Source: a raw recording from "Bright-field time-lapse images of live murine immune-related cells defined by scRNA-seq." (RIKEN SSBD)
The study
The depositors filmed single live mouse cells in bright field, then isolated each one with an automated cell picker and profiled it by single-cell RNA sequencing, which gave its type. One set covers three cell lines (T cell, leukemia, hematopoietic progenitor); another covers primary blood CD4+ T, CD8+ T and B cells.

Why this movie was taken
It is one of many recordings in a collection pairing a cell's appearance over time with its sequenced type; it was not chosen for any event. This cell was assigned to the leukemia line; the three lines were apparently imaged as a mixture (inferred from the file name). No treatment or stimulus is recorded. Greyscale transmitted light, Nikon Ti2-E, 20x objective, one focal plane; brightness is optical contrast and depends on focus, not a reporter. 30 frames, 1 min apart, 0 to 29 min. The field is a 32 x 32 µm crop, enlarged 4x from 100 x 100 pixels, so fine detail is limited. The crop appears re-centred on the cell in each frame, so travel across the dish cannot be read. Medium, temperature and substrate are unknown.

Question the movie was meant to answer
What do the shape, outline and internal texture of this cell look like over 29 minutes, and do they change?

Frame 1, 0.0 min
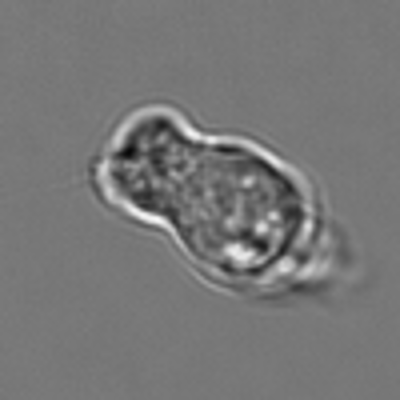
This is a single living mouse leukemia-line cell, a blood-lineage cell whose shape is set by a thin actomyosin cortex under a flexible membrane, with a large nucleus taking up much of its volume. In such cells generally, actin polymerisation pushes the membrane out where the cortex is protrusive, and myosin II contraction squeezes the cell body elsewhere; imbalance between the two turns a sphere into a polarised, crawling or blebbing cell. Nothing is recorded as being added, so the film probes the cell's spontaneous shape and internal organisation before its RNA is sequenced.

The cell is already strongly polarised: it is about 20 µm long, with a shallow waist separating a narrower, coarsely granular lobe from a wider body. The wider body's smoother central texture probably marks the nucleus, while the granular lobe is probably organelle-rich cytoplasm. Bright inclusions, possibly vesicles or lipid droplets, cluster at the far end of the body, beyond which blurred material could be an out-of-focus protrusion, a trailing uropod, or attached debris. The sharp, continuous outline argues for an intact membrane. The waist suggests cortical contraction; unequal lobes make cytokinesis less likely, but one frame cannot exclude it or say which end leads.

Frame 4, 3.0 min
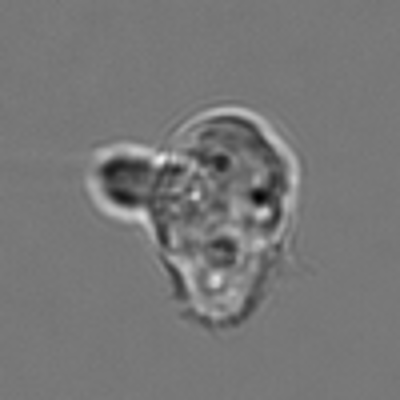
The cell has gone from a two-lobed body to one with a probable front and rear: a thin sheet spreads from one side while the narrow lobe tightens into a stubby knob. Between 1 and 2 min the body put out a flat extension about 6 µm long. By 3 min it tapers in a new direction with a ragged edge. Its weak edge halo means it is thin, which fits an actin-driven lamella, probably Arp2/3-branched, better than a smooth, round bleb.

The knob keeps a thick, bright rim and loses its coarse granules, as expected if myosin II squeezes the cortex at its neck and pushes cytoplasm into the body. A faint thread trailing from its tip suggests a uropod with a membrane tether or retraction fibre. The small knob and persistent sheet make cytokinesis still less likely, and the blurred material seen at the start was plausibly an earlier protrusion. New dark round bodies could be vacuoles, macropinosomes or organelles shifting in focus.

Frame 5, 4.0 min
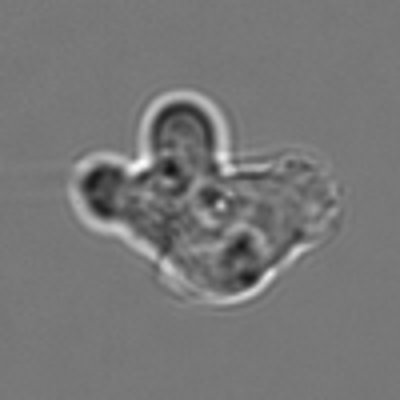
The cell has redirected its front within a minute and pushed out a second, different kind of protrusion. The tapered sheet has pulled back into a rounded, bright-edged flank, while a thin, ragged-edged lamella now spreads from a neighbouring side, opposite the knob. Actin assembly has probably shifted there, so the front I assigned at 3 min was transient, although the knob and its faint thread persist as a likely rear.

Between knob and lamella, the former dome has become a smooth, thick lobe about 6 µm wide with pinched shoulders. Part of that shape comes from the dome's flank sinking in beside it. Its round outline and sparse granules fit a bleb: myosin II raises internal pressure, and cytoplasm flows out where the cortex is weak or detached. A blunt actin-filled lobe, or part of the nucleus squeezed into the bulge, remains possible. The dark round bodies have rearranged, consistent with the contents being stirred or changing focus.

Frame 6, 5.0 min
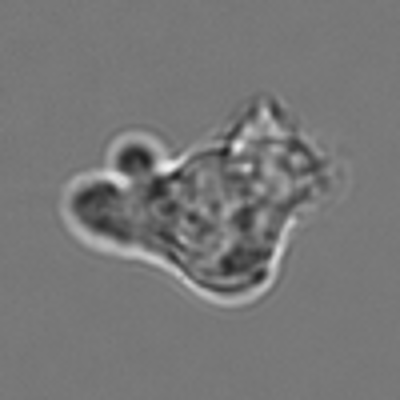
The cell is withdrawing its bleb-like lobe while keeping its ruffling front, so its polarity has lasted longer than a minute. The smooth lobe has shrunk from about 6 to 3-4 µm wide and now sits against the rear knob. Rapid shrinkage fits bleb retraction, in which actin rebuilds under the membrane and myosin II pulls it in. It also makes a nucleus filling the lobe less likely. Its rearward position could reflect cortical flow or the body advancing past it, though at one frame a minute it could also be a new, smaller bleb.

The knob has lengthened and its neck has eased, so expelled cytoplasm may have partly refilled it; its trailing thread is now hardly visible. Opposite, the lamella has become an angular sheet with folded ridges and a pointed tip, as expected if actin assembly continues but parts of the edge lift into ruffles. The flank below it has drawn in. The large dark bodies have given way to smaller scattered granules, through mixing or a focus change.

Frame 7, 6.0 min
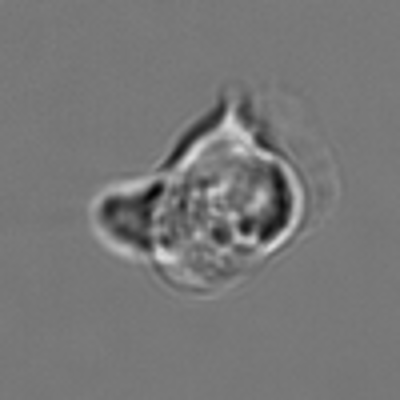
The cell has pulled in much of its ruffled front and rounded up, shortening from about 21 to 17 µm. The angular sheet has collapsed to a narrow peak. Contrast along its edges is reversed relative to the knob, so this margin probably lies at a different height, as expected if the sheet folded upward; a membrane tether pulled taut is also possible. Beside the peak, the former front has become a smooth, convex, thick-edged flank, suggesting that cortical tension or cytoplasmic pressure now dominates there. A very faint arc about 3 µm beyond it may be a thin remaining veil or a defocused ruffle.

The bleb-like lobe has gone, which supports retraction, although merger into the knob or neighbouring flank cannot be excluded. The knob persists as the likely rear, shorter and sharply set off from the granular body. The opposite flank has lost its strong rim, so it has thinned or shifted in height. Two dark round bodies, possibly vacuoles, now stand out near the rounded flank.

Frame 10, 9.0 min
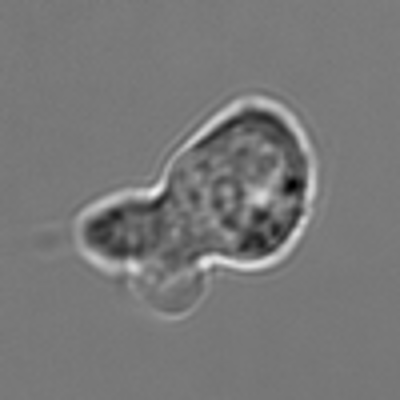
The cell is alternating between protrusion and contraction along a knob-to-front axis that has outlasted each individual protrusion. By 7 min the peak had gone, and a ridged ruffle stood opposite the knob, where the faint arc had been. That supports reading the arc as a thin actin veil. At 8 min the knob's neck opened and the cell became a smooth cylinder behind a blurred veil. Cytoplasm probably re-entered the knob as contraction at its neck relaxed.

By 9 min the front veil has gone, leaving a blunt, thick-edged head, while the waist has tightened. The rear thread, faintly traceable throughout, now carries a dark bead about 2 µm behind the knob, perhaps a swelling of the tether. Beside the knob, a pale, round bulge about 6 µm wide has appeared within a minute. This fits a bleb driven by contractile pressure; a line near its base could be old cortex left behind, though a thin, folded sheet is possible. A similar thin-rimmed bulge lay there at 6-7 min but not at 8, suggesting a recurrently weak cortex. Dark bodies remain clustered in the head, favouring real vesicles or vacuoles.

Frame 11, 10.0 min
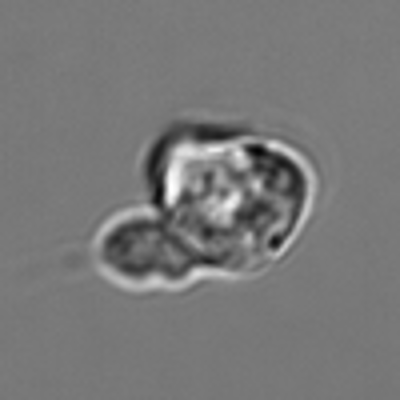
The cell has resorbed its side bulge and contracted into a compact body set off from the knob by a deep cleft. The roughly 6 µm bulge disappeared within a minute, leaving a thick-rimmed, slightly scalloped flank beside the knob. A bleb pulled in by rebuilt cortex and myosin II remains possible, but in other cells retraction takes about 1-2 min (PMC4632591), so this loss is fast for so wide a bleb, and a thin sheet folding back would look similar.

On the opposite side, the flank that sloped straight into the neck has swollen into a steep shoulder. Its reversed edge contrast suggests that this margin has risen out of the focal plane, as at 6 min, so cortical tension may be rounding and lifting the body while displaced cytoplasm fills the shoulder. The oblique line across the neck is probably a cortical fold or body overlapping knob; it is not evidence of a division septum. The knob, rounder but still trailing its thread, remains the likely rear, and the bead on the thread has come slightly closer to it. The internal granules have rearranged, but focus may explain part of that.

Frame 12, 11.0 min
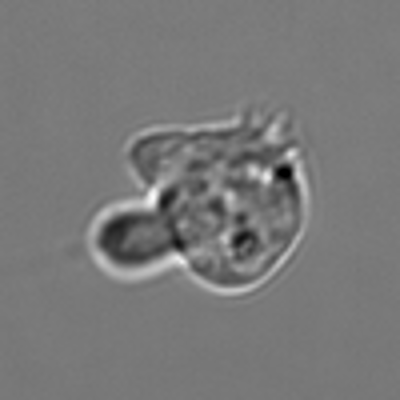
The cell has re-spread its raised shoulder into a thin flap and started a ridged front, while the rear pinches off more cleanly. The steep, reversed-contrast shoulder is now a low-contrast, thin-rimmed flap overhanging the cleft beside the knob, about 1 µm further out. This supports the idea that the margin was lifted. The shoulder may have been a folded sheet that has since lain down, rather than purely a cytoplasm-filled bulge as I suggested. At the flap's far end, short ridges or spikes of 1-2 µm project, probably actin-rich ruffles seen edge-on or bundled filopodia; retraction fibres are also possible.

The knob has become a smooth oval without its scalloped bump. The flank on its other side has swollen, so the neck is now indented from both sides. A tightening actomyosin cortex would push cytoplasm into the body this way. The bead on the rear thread has moved in from about 2.3 to 1.3 µm behind the knob over two minutes, as if the tether were being drawn in or its swelling were sliding along it. The oblique line has gone, which favours a fold. A ring-like body about 2.5 µm wide, possibly a vacuole or macropinosome, is now distinct in the cytoplasm, though focus may have revealed it.

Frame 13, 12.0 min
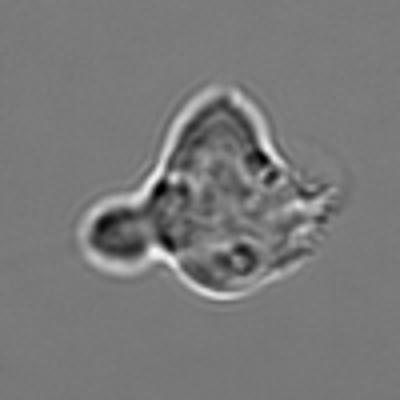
The cell has moved its ruffling front back onto the axis opposite the knob and gathered its side flap into a thick, pointed lobe. The ridged edge now fans out where the blunt, thick-edged flank was a minute ago, probably because actin assembly moved along the margin or a new ruffle formed there. The knob and the ring-like body have kept their relative places, which argues against the whole cell having simply rotated. A faint arc beyond the ridges may be another thin veil, as at 6 min.

The flap overhanging the cleft has gone, so the body now slopes smoothly into the neck. In its place a cone about 6 µm tall has a bright rim, suggesting that cytoplasm filled it. Its taper fits an actin-supported pseudopod better than a round bleb, although a flap folding up on itself is possible. The knob is shorter and rounder, as continued contraction would produce. The ring-like body persists with a clearer pale centre, favouring a real vacuole or macropinosome.

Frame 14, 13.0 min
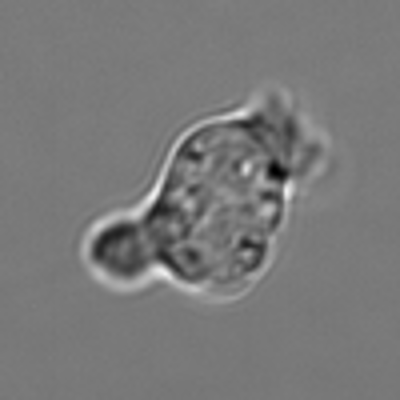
The cell has pulled in both its side cone and its ridged front, and now ruffles from the shoulder between them. The cone has flattened into a rounded flank within a minute, so its cytoplasm probably flowed back into the body as cortical tension rose or its actin support disassembled. Where the ridges were, the margin is smooth and drawn in, while a blurred, lobed veil projects about 3-4 µm from the neighbouring shoulder. Its blur suggests an actin-rich ruffle lifted out of focus, although a small cluster of blebs or folded remains of the cone could look similar.

The knob and ring-like body have turned only slightly relative to each other, so actin assembly has probably shifted around the margin, still broadly opposite the persistent rear. Beneath the ring-like body, a pale crescent about 1 µm deep is probably a thin lamella or shallow bleb free of organelles. Granules are sharper throughout, reflecting crowding in the compacted body or a focus change.

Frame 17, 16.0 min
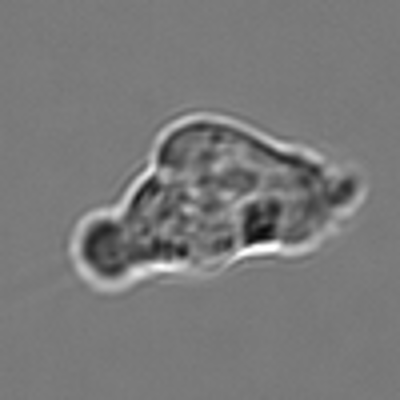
The cell has run through another cycle of extension, rounding and re-extension, while blebs probably opened in turn on the two sides of its neck. By 14 min the neck had widened and the front bore spiky projections, probably actin-rich ruffles or filopodia. A pale, thin-rimmed bulge about 4-5 µm wide protruded from one side of the neck. At 15 min the body had rounded behind a scalloped, finely spiked edge, with a similar bulge on the other side. Both are gone now, fitting contractile pressure followed by cortical repair, although thin folded sheets remain possible. The recurrently weak cortex I suggested at 9 min may therefore be a broader property of the neck region.

The cell is now about 24 µm long, its front narrowed to a small dark tip, perhaps a collapsed ruffle. The knob still trails its thread, supporting a stable rear. The ring-like body is no longer distinct; a dark organelle cluster lies along that flank.

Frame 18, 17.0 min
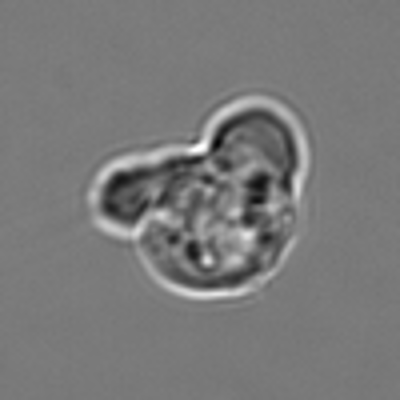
The cell has contracted along its long axis and displaced cytoplasm sideways, shortening from about 24 to 17-18 µm within a minute. Its dark front tip is gone. Beside that former front stands a smooth dome about 7-8 µm wide, while the opposite flank, indented at 16 min, has swollen into a broad curve with an organelle-poor margin. Myosin II contraction raising internal pressure would explain both changes.

The dome's round outline, sparse granules and faint arc near its base, perhaps old cortex, fit a bleb. It could instead be the earlier hump reshaped, a blunt actin-supported lobe, or part of the nucleus pushed into it. If it is a bleb, weak cortex is not limited to the neck.

The knob has become a stubby cylinder, open to the body along one side but cleft on the other, so its contents probably still exchange with the body. Its thread is hardly visible. Dark organelles now lie near the dome's base and in the swollen flank, consistent with cytoplasmic flow, although rotation or focus may contribute.

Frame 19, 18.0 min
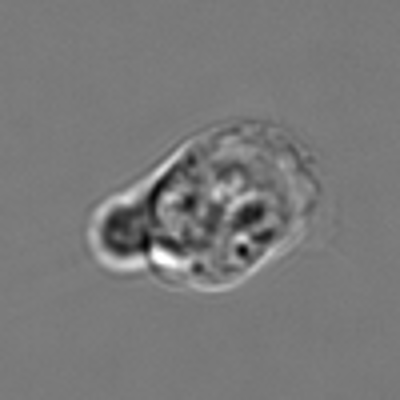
The cell has replaced its smooth dome with a broad, thin front and re-formed its knob-to-front axis, probably by shifting from pressure-driven bulging to actin-driven protrusion. The dome's thick edge has given way to a low-contrast, finely ridged margin, as expected of a ruffling lamella. The cell as a whole has drawn in sideways, from about 16 to 13 µm across that axis, so this is a redistribution rather than overall spreading. A bleb may have retracted as this sheet formed, or the dome itself flattened as actin assembled beneath its membrane. The latter would favour a blunt actin-supported lobe over the simple bleb I preferred at 17 min.

The rear has rounded from a stubby cylinder into a ball about 5 µm wide, consistent with renewed contraction at its neck. One flank now runs nearly straight from the neck toward the front, suggesting cortical tension. On the other, a translucent, thin-rimmed bulge about 3 µm wide overlaps the body's edge. It could be another neck bleb, or a thin remnant of the swollen flank. Dark organelles remain behind the new front, leaving its margin organelle-poor.

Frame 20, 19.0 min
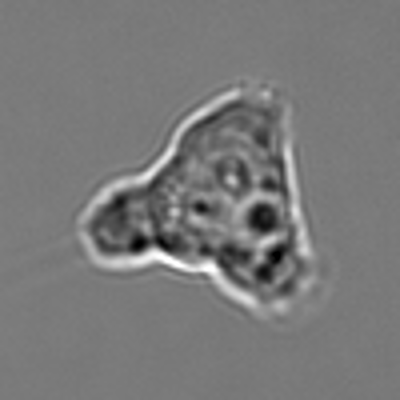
The cell has replaced its single broad front with two competing corners, becoming triangular as the margin between them pulls straight. The ridged lamella has given way to a bright, taut edge about 12 µm long. Small beaded ruffles remain at one corner and a blurred veil about 2 µm wide at the other. Actin assembly has probably become confined to these corners, with contractile cortex or an actin cable drawn tight between them; a sheet folded upward along that edge could look similar.

The translucent bulge beside the neck has gone and that flank has drawn inward, fitting bleb retraction or loss of a thin fold. The knob has widened, its neck opening to about 6 µm, and dark granules now lie inside it, supporting cytoplasmic exchange with the body. Its thread is visible again, so the rear identity persists despite the divided front. A dark, previously elongated body now appears round and about 2 µm wide, plausibly a vacuole that rounded, rotated or came into focus.

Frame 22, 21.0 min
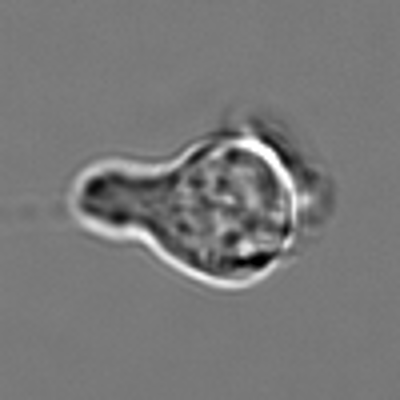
The cell first resolved its divided front in favour of one corner, then withdrew both and rounded up behind its persistent rear. By 20 min the corner with beaded ruffles had spread into a thin, ridged lamella, while the other lost its veil and became a smooth, thick-rimmed lobe. Actin assembly had probably concentrated at the winning corner. Within the next minute the body narrowed from about 18 to 12 µm, probably as cortical contraction overtook protrusion. Blurred folds now lie about 3 µm beyond its bright front edge, most likely lamella lifted out of focus, although small blebs are possible.

The knob has lengthened into a stalk that merges smoothly with the body and still trails its thread. Displaced cytoplasm may have entered it, or the body may have pulled against an anchored tail. The thread again carries dark beads, one about 2 µm behind the knob at 20 min and two at 21 min, resembling the bead of 9-11 min. Their return favours swellings of the tether, or material carried along it, over one piece of stuck debris. The distinct round body was already gone at 20 min, so my vacuole reading at 19 min is less secure; focus or rotation could explain its brief appearance.

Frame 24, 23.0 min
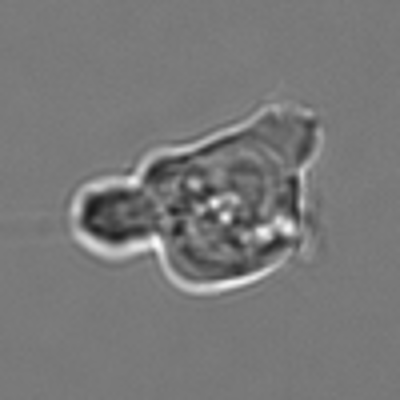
The cell has re-spread its front and then focused it into a single pseudopod, while its rear pinches back into a knob. By 22 min the bright front edge and blurred folds had given way to a thin-rimmed, low-contrast margin reaching into the space they occupied. This supports reading the folds as lifted lamella that settled again.

By 23 min one front corner carries a blunt, organelle-poor pseudopod about 4 µm wide with a finely ruffled tip, fitting actin assembly concentrated there, although pressure may help fill it. The adjoining margins have straightened, as cortical tension would produce, and a small blurred ruffle remains at the opposite corner.

The stalk has shortened, with sharp notches at its neck and bulging shoulders, probably as myosin II squeezed cytoplasm forward; its faint thread persists. Curved lines behind the pseudopod may outline the nucleus or old cortex. A dark oval body about 3 µm long appeared only at 22 min, so focus or rotation may explain it.

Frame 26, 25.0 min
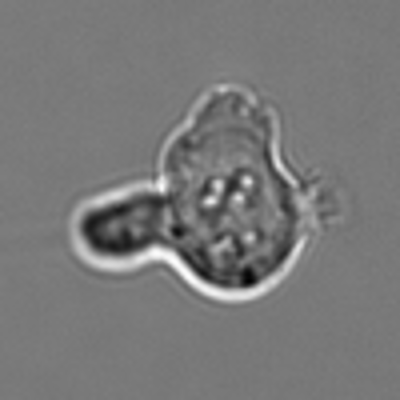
The cell has narrowed its pseudopod into a spiky front and then opened a second lobe at its side, so protrusion is divided again. By 24 min the blunt pseudopod had become a tapered tuft of roughly parallel ridges, while the neck opened and the body became pear-shaped. A minute later, short spikes of about 2-3 µm radiate from the margin opposite the knob. Their fine, branched look fits actin-bundled filopodia or folded ruffles, though retraction fibres left by a collapsing sheet are possible. The tuft may have shifted along the edge or re-formed there.

The side lobe, about 6 µm wide and thin-rimmed, has few large granules and a curved line at its base, perhaps old cortex. This fits a bleb, although its uneven, interrupted rim leaves room for an actin-driven lamella. The neck is sharply notched on that side again, probably by renewed contraction, while the knob is longer. Its thread is barely visible. Bright inclusions remain clustered in the body, favouring real vesicles or lipid droplets.

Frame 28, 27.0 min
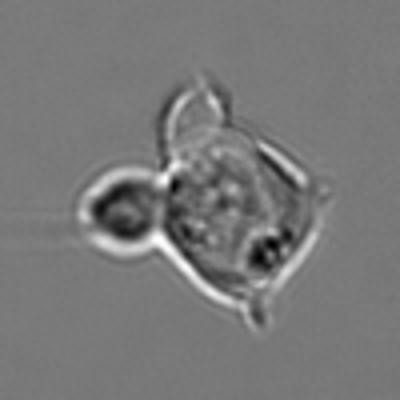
The cell first merged its side lobe into one broad body, then pulled its margins taut into an angular shape with protrusions confined to its corners. By 26 min the frontal spikes had gone, and the lobe's basal line had given way to granular cytoplasm. Any old cortex there had probably disassembled, letting the lobe fill.

By 27 min straight margins link the corners, as expected from cortical tension. The cell has not shrunk in outline: with its corner protrusions it covers about a tenth more area than a minute earlier, so tension is probably acting between points that stay extended or attached. A nearly granule-free, pointed pouch about 5 µm wide stands beside the neck. Its reversed edge contrast suggests it rises out of focus. The tip favours a folded sheet or membrane held at a point over a simple bleb. A stub about 2 µm long at another corner could be a collapsed ruffle or retraction fibre.

The knob has shortened and rounded, probably through renewed neck contraction, and its thread is clearer. The line across the neck is probably a fold again, given the earlier reopenings. Dark bodies now form a compact cluster, perhaps vesicles gathered beside the nucleus, though focus may contribute.

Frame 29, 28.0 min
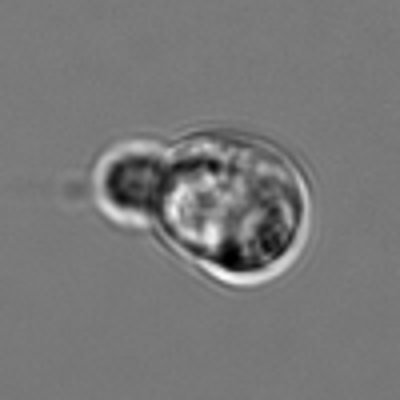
The cell has pulled in all its corners and rounded up in front of its persistent rear. The body went from an angular shape, about 20 µm across with its projections, to a smooth oval of about 12 µm within a minute, and the cell's outline lost about a quarter of its area. Cortical tension probably rounded the body once the corners lost their actin support or attachment. The pointed pouch is gone, leaving a thin-rimmed, low-contrast layer 1-2 µm deep along that flank. This fits a membrane sheet folding down better than a bleb pulled in by rebuilt cortex, though either is possible.

The knob is shorter, and its line across the neck has disappeared, which supports a fold and argues further against a septum. The thread persists and carries a dark bead less than 2 µm behind the knob. Similar beads sat on it at 9-11, 20-23 and 26 min, so a recurrent swelling of the tether, or material moving along it, is likelier than one piece of attached debris. The compact dark cluster has spread along the far margin and bright patches fill the body near the neck, as organelles crowd together or shift in focus.

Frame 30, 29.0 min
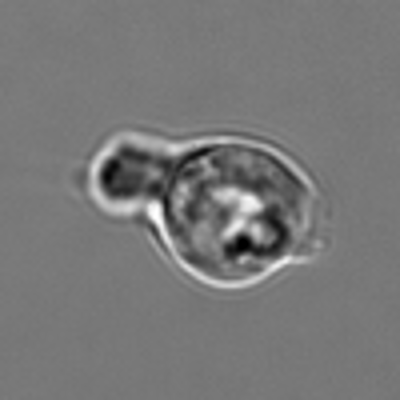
The cell has begun protruding again opposite its knob, starting from the rounded state. A low-contrast veil now extends about 2-3 µm beyond the body, with a short spike at one side, probably a new actin-rich ruffle, although a retraction fibre could also make the spike. The thin layer along one flank has given way to a thick, bright edge, as expected if a sheet was withdrawn or changed height. On the other flank, a bright wedge and doubled rim beside the neck probably mark a narrow membrane fold.

The knob has lengthened slightly, and a dark curve again separates it from the body. This curve continues the body's round contour, so it is probably cortex or body overlapping the knob, not a septum. The bead now touches the knob and the thread is barely visible. The bead of 9-11 min also moved in until it met the knob, so tether membrane may repeatedly be drawn into the rear. Dark organelles have moved inward from the margin, though focus may contribute.

Over 29 minutes, shape and texture changed almost every minute, but the knob-to-front axis broadly persisted, with no completed division or visible lysis.

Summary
This leukemia-line cell kept a broadly stable front-rear axis while continually rebuilding its surface. In such cells, actin assembly extends thin fronts, while myosin II tenses the cortex and raises internal pressure; here both are inferred from shape. The cell began two-lobed and about 20 µm long. By 2 min it had a thin sheet and a narrow knob, the probable rear. A faint thread ran back from the knob beyond the field in nearly every frame, carrying dark beads at 9-12, 20-23, 26 and 28-29 min. The front was unstable: it moved at 4 min, collapsed by 6 min, ruffled again at 7 min and was blunt by 9 min. A smooth, thick-rimmed lobe, the most bleb-like protrusion, stood out at 4 min, shrank at 5 and was gone at 6. Paler, thin-rimmed bulges lay beside the neck at 6-7, 9, 14 and 15 min, and a broad dome at 17 min. The cell stretched to about 24 µm at 14 and 16 min, shortened to about 18 µm at 17 min, formed two competing corners at 19 min and rounded by 21 min. Re-spreading, an angular outline at 27 min and rounding at 28 min followed, with a new veil at 29 min. The neck widened and narrowed repeatedly, without completed division or visible lysis.

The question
The movie answers this clearly for shape and outline, and partly for texture. The cell alternated between two-lobed (0 min), knobbed with a side bulge (9 min), elongated (16 min), pear-shaped (21 min) and rounded with a knob (29 min). The area it covered ranged from about 160 to 220 µm² and could change by a quarter within a minute. Its outline switched among thick smooth rims, thin bulges and ragged veils. Internal texture also changed: dark bodies scattered, clustered and vanished, while a group of bright inclusions lasted from about 22 to 26 min. One focal plane cannot separate organelle movement from focus or rotation, and the nucleus was never securely identified. Crawling cannot be judged because the crop is re-centred. One cell cannot show whether these features distinguish leukemia cells. Among three other leukemia-line recordings, two carried a knob that came and went and one had no lasting knob; a progenitor cell had a granular rear lobe, and one T-line cell stayed nearly round.

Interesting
1. The knob outlasted every front, and its direction from the cell's centre stayed within about 35 degrees. That direction swung together with the thread, so an anchored tether may help hold the axis; a uropod with its own stable identity is the alternative. Beads twice moved in until they met the knob (9-12 min at about 0.5 µm/min; 28-29 min), as if tether membrane were drawn in or cargo slid along it. In another leukemia-line cell a similar knob vanished within a minute and later re-formed, so such a rear is not always permanent. Uncropped tracking with labelled membrane, myosin II and ezrin, plus cutting the thread, would test whether the axis is lost.

2. Round bulges recurred around the neck. In Dictyostelium, blebs favour concave outline because membrane tension helps detach membrane from cortex, but not on the flanks of the uropod (PMC5532237), so a rear neck is an ambiguous site. The 4-6 min lobe matches the known time course, 10-30 s of expansion and 1-2 min of retraction (PMC4632591). The thin-rimmed bulges at 9, 14 and 15 min each went within a minute and are less secure; folded sheets remain possible. Imaging membrane and F-actin every few seconds, with and without blebbistatin, would distinguish a membrane that first lacks actin from a sheet containing it.

3. Protrusion and rounding alternated without a detectable rhythm. Compact frames were usually followed by re-expansion, but no more strongly than if the frames were shuffled, so the film does not show that rounding triggers protrusion. In other migrating cells, RhoA and Rac1 activities oscillate at the front while RhoA stays high at the rear (PMC7380942), which could produce a restless front and a steady rear like these. Confidence is low with 30 frames; longer, faster recordings with RhoA and Rac1 activity sensors, and ROCK inhibition, would test it.

